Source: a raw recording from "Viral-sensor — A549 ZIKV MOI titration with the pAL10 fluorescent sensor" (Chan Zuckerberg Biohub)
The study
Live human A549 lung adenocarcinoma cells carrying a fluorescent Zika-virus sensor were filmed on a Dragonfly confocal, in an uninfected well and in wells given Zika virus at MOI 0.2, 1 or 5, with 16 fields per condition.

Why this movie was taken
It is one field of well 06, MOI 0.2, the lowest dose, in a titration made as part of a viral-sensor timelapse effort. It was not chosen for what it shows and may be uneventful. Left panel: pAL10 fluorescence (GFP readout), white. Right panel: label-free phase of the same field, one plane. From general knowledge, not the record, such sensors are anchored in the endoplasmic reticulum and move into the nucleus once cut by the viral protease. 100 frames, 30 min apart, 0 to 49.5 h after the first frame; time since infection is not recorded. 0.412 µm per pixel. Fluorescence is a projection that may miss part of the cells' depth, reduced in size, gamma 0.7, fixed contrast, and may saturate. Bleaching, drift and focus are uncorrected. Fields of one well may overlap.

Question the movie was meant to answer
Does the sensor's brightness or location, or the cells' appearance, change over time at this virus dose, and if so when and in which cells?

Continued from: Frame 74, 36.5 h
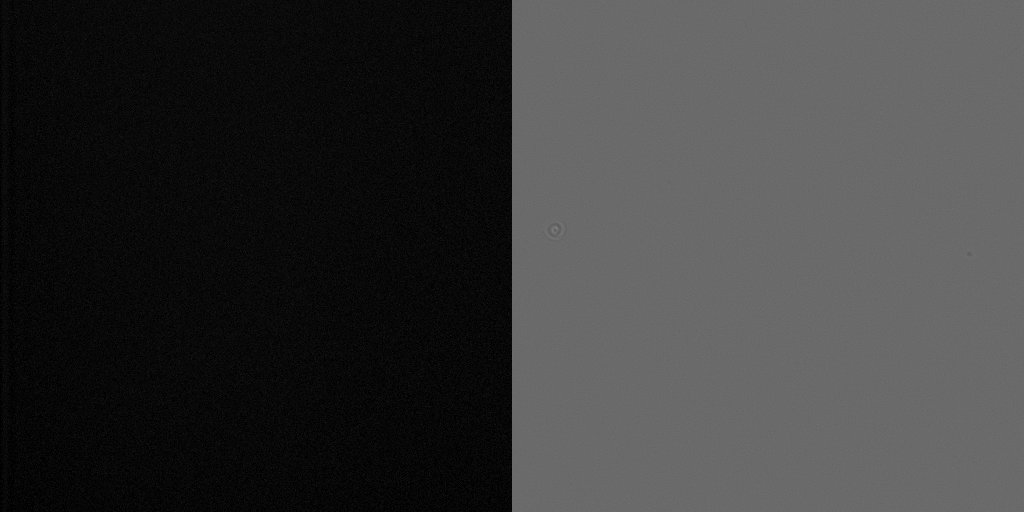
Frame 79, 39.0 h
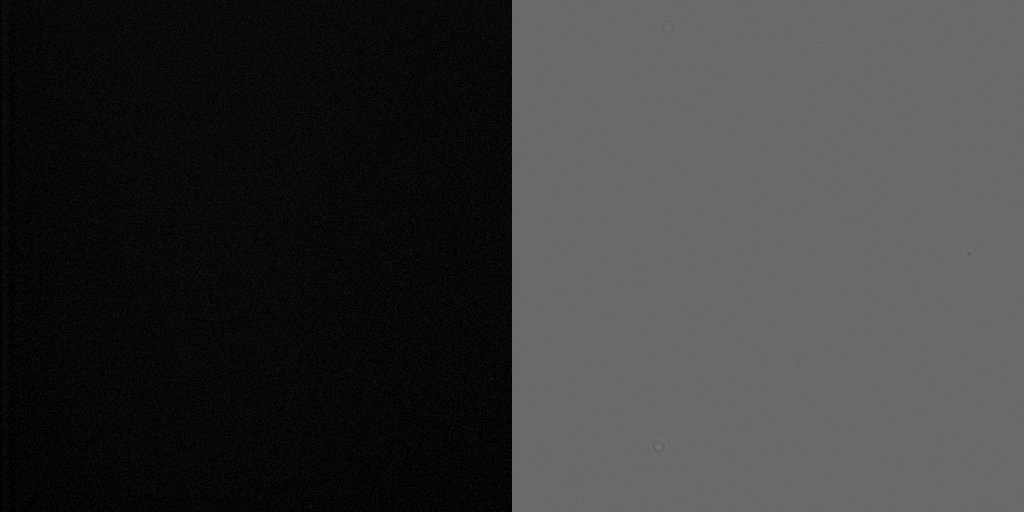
Loose bodies are being carried through the field in a shared direction, and still no attached A549 cell is readable. The body seen at 36.5 h crosses to the opposite side by 38 h if it is the same one throughout, with steps that vary from about 15 to 90 µm per half hour. A second enters by 37.5 h with a smaller, fainter companion, and another comes over the edge by 38 h. The second and this last one, far apart, make nearly the same move between 38.5 and 39 h. Independently crawling cells would not match like that, so a common flow probably carries them. Stage drift does not explain it, because a faint particle elsewhere in the field stays in place throughout, and between 37.5 and 38 h one body moved about twice as far as another.

A suspended cell normally sinks within minutes, yet these bodies stay visible for an hour or more. They may be sliding over a surface, or be buoyant droplets or bubbles. Shed cells remain possible, but the greater number now could also reflect better focus, and pAL10 stays at background, so nothing ties them to Zika.

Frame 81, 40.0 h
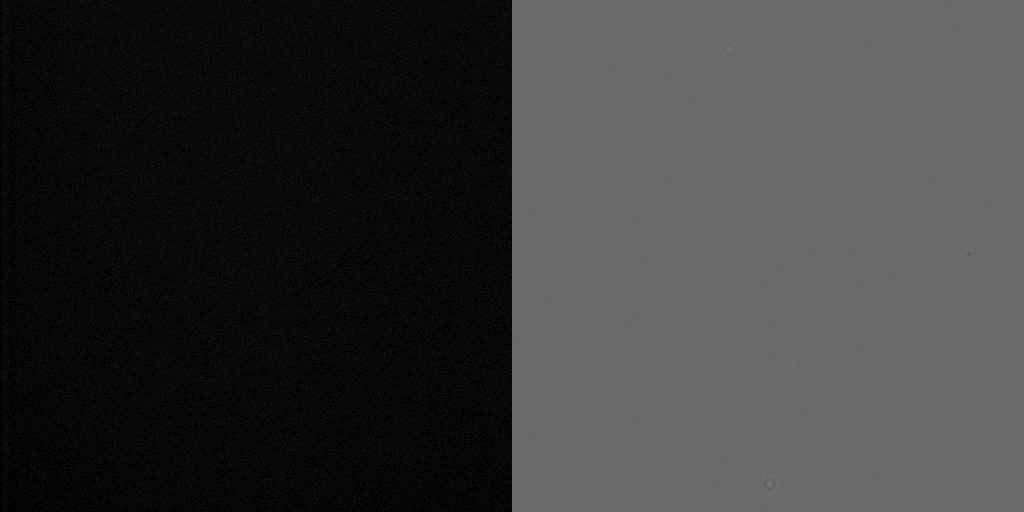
Two clear loose bodies continue to be carried through the field, with a fainter one ahead of the leading body, and no attached A549 cell becomes readable. Both clear bodies move the same way from 39 to 40 h and quicken after 39.5 h, but the trailing one no longer keeps step: in the second half hour, one travels about 33 µm and the other about 15 µm. A rigid shift of the stage would move both equally, so this supports transport by slow flow or convection in the medium. The unequal speeds could mean that they lie at different heights in the flow, or that one briefly sticks to or drags on a surface.

Ringed bodies may be visible while out of focus, so their persistence does not fix the plane at the well bottom. Their identity remains open: shed cells, fragments or droplets. None shows pAL10 signal above background, so they give no evidence of Zika protease activity or virus-driven death.

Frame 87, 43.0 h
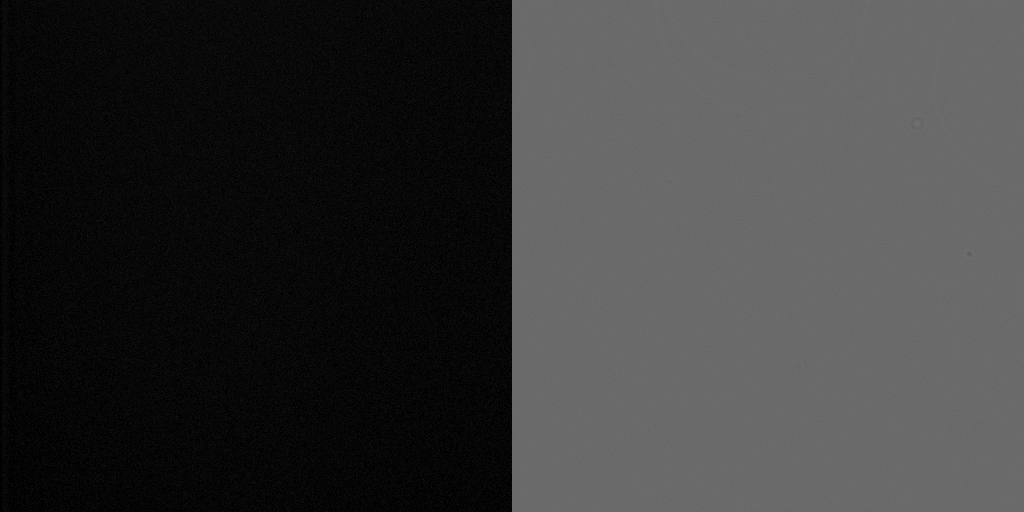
Loose material keeps drifting through the field between 40 and 43 h, and no attached A549 cell becomes readable. One of the two bodies at 40 h is near the field's edge by 40.5 h and gone by 41 h. A ringed body at 41 h, perhaps the other one from 40 h, seems to fade, then is clearer and farther along the same general direction by 42.5 and 43 h. It moves slowly at first, then jumps between 42 and 42.5 h. This identity is tentative because it is barely visible in some frames. Such fading fits a body changing height in moving medium better than one crawling on a surface.

A small cluster with several rings appears at 41.5 h and is gone by 42 h. It could be clumped debris or a few detached cells. The pAL10 signal stays at background throughout, so none of this material shows cleaved sensor, and any link to Zika-driven death remains a guess.

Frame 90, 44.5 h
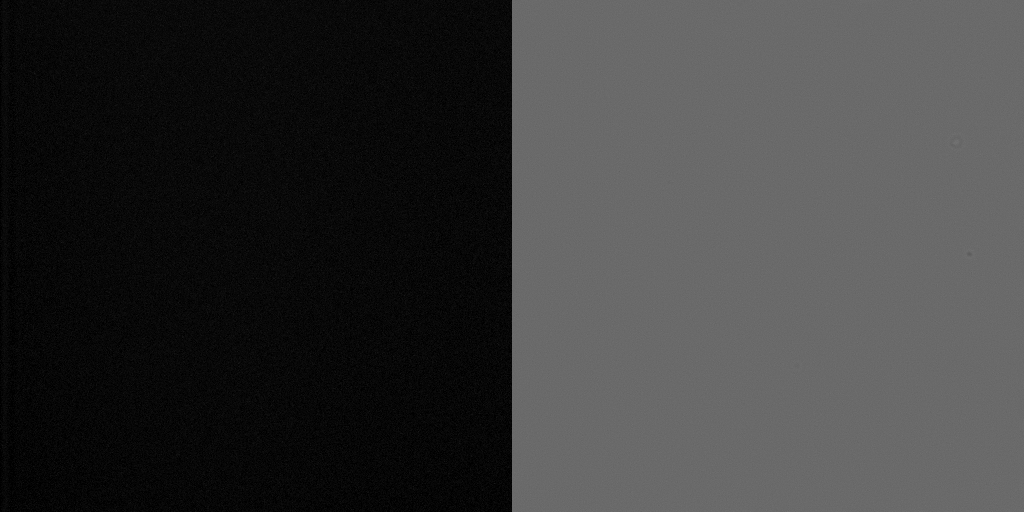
Loose material is still moving through the field between 43 and 44.5 h, now slowly, and no attached A549 cell becomes readable. The ringed body from 43 h keeps the same general direction and covers under a tenth of the field's width, with a shorter last step than the two before. Its earlier jump followed by this slowdown fits uneven transport in moving medium, or drag against a surface.

At this pace, speed alone no longer excludes active crawling, but the body stays a round ring with no spread edge or protrusion, so passive movement remains likelier. Slow stage drift is not the cause, because the faint particle that sharpened earlier holds its place while the body moves about 18 µm. That particle, now nearly sharp, also suggests that the plane lies close to some surface; if this is the well bottom, the patch is bare.

The body carries no pAL10 signal above background. Even this late, when spread from an initial infection would be plausible, the field gives no test of protease activity or virus-driven death at MOI 0.2.

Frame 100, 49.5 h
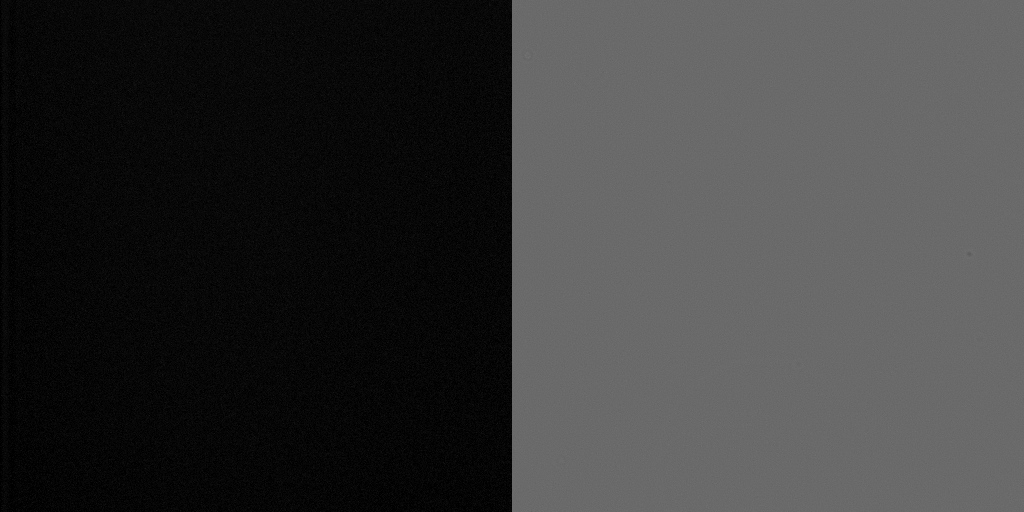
No attached A549 cell becomes readable before the recording ends, and the drifting bodies become smaller and fainter. The ringed body from 44.5 h almost stops by 45 h, then jumps about 25 µm to the field's edge by 45.5 h and is gone by 46 h, so it was still being carried, with no sign of attaching and spreading. A much fainter dot enters by 47 h and travels about 125 µm in the same general direction by 49 h. A very faint ring near the edge at 49.5 h may be another body entering, but one frame cannot confirm it. The number of bodies did not keep climbing, so rising shedding is not supported; changing flow or focus probably explains them as well.

pAL10 shows no ER or nuclear signal to the end, although other fields of this well contain cells with sensor-filled nuclei. At least 49.5 h after filming began, this field gives no evidence for or against protease cleavage, spread or virus-driven death at MOI 0.2. A bare patch and a plane away from the cells remain unresolved, so it should be left out of scoring rather than counted as negative.

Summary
In this system, A549 cells carry pAL10, a sensor probably held at the ER until the Zika NS2B-NS3 protease cuts it and frees its fluorescent part to enter the nucleus. At MOI 0.2, random infection would reach about one cell in five or six first, and new virus could then spread to others. None of these steps could be watched here, because no attached A549 cell became readable from 0 to 49.5 h and pAL10 stayed at background apart from isolated points at 18.5, 19.5, 23 and 27.5 h. Each point lasted one frame and was far smaller than a nucleus, and similar points occur in an uninfected well, so they are probably detector hits. In phase, broad fringes from objects far out of focus came and went. A small body drifted through at 15.5 to 18.5 h and several clearer ringed bodies from 32 h, often tens of micrometres per half hour, without attaching or showing pAL10 signal. They could be debris, droplets or shed cells. A bare patch and a plane away from the cells both remain possible.

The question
This movie does not answer the question at all. No frame shows a cell whose sensor brightness, sensor location or appearance could be compared over time: 0, 16 and 49.5 h are equally without an ER network, a nucleus or a cell outline. The point at 23 h is not a nucleus accumulating cleaved sensor, since it was absent at 22.5 h and 23.5 h. The ringed bodies at 39 h show that loose material was present, not that cells had died of infection. Other fields of the same well do show ER-marked cells in focus, and one has a sensor-filled nucleus by about 20 h, so the failure is local to this field. The absence of signal is missing data for MOI 0.2, not evidence that the protease was inactive, so the field should be excluded from scoring.

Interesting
1. Clear drifting bodies became common only from 32 h, though a faint one crossed at 15.5 to 18.5 h. A particle fixed in the field sharpened slowly from a blurred ring to a compact core over much of the recording, so drifting focus may have revealed later bodies, and their number did not keep rising. Confidence in late shedding of cells is low. Counting bodies at a verified focus in all fields of the uninfected and infected wells, with a death stain, would test for a link to dose.

2. The bodies shared a general direction but moved at unequal speeds between 37.5 and 40 h, while the fixed particle held its place. I am confident that this is not stage drift and fairly confident that it is passive transport, and less sure whether it is convection or sliding over a surface. If such flow also reaches the cells, it could carry new virus away from its source and blur local spread. Tracer beads and faster imaging would measure it.

3. No cell visibly entered the field in 49.5 h, although cells crawled into gaps in other fields. This field also lacks most of the small fixed particles that dot the bare ground between cells elsewhere, and it has broad fringes not seen in the gaps compared, which suggests a plane away from the well bottom for at least the earlier part. The particle that came nearly into focus late, with no cell beside it, points instead to a bare surface if that surface is the well bottom. Confidence in either is low. A z-stack with a nuclear stain would decide.

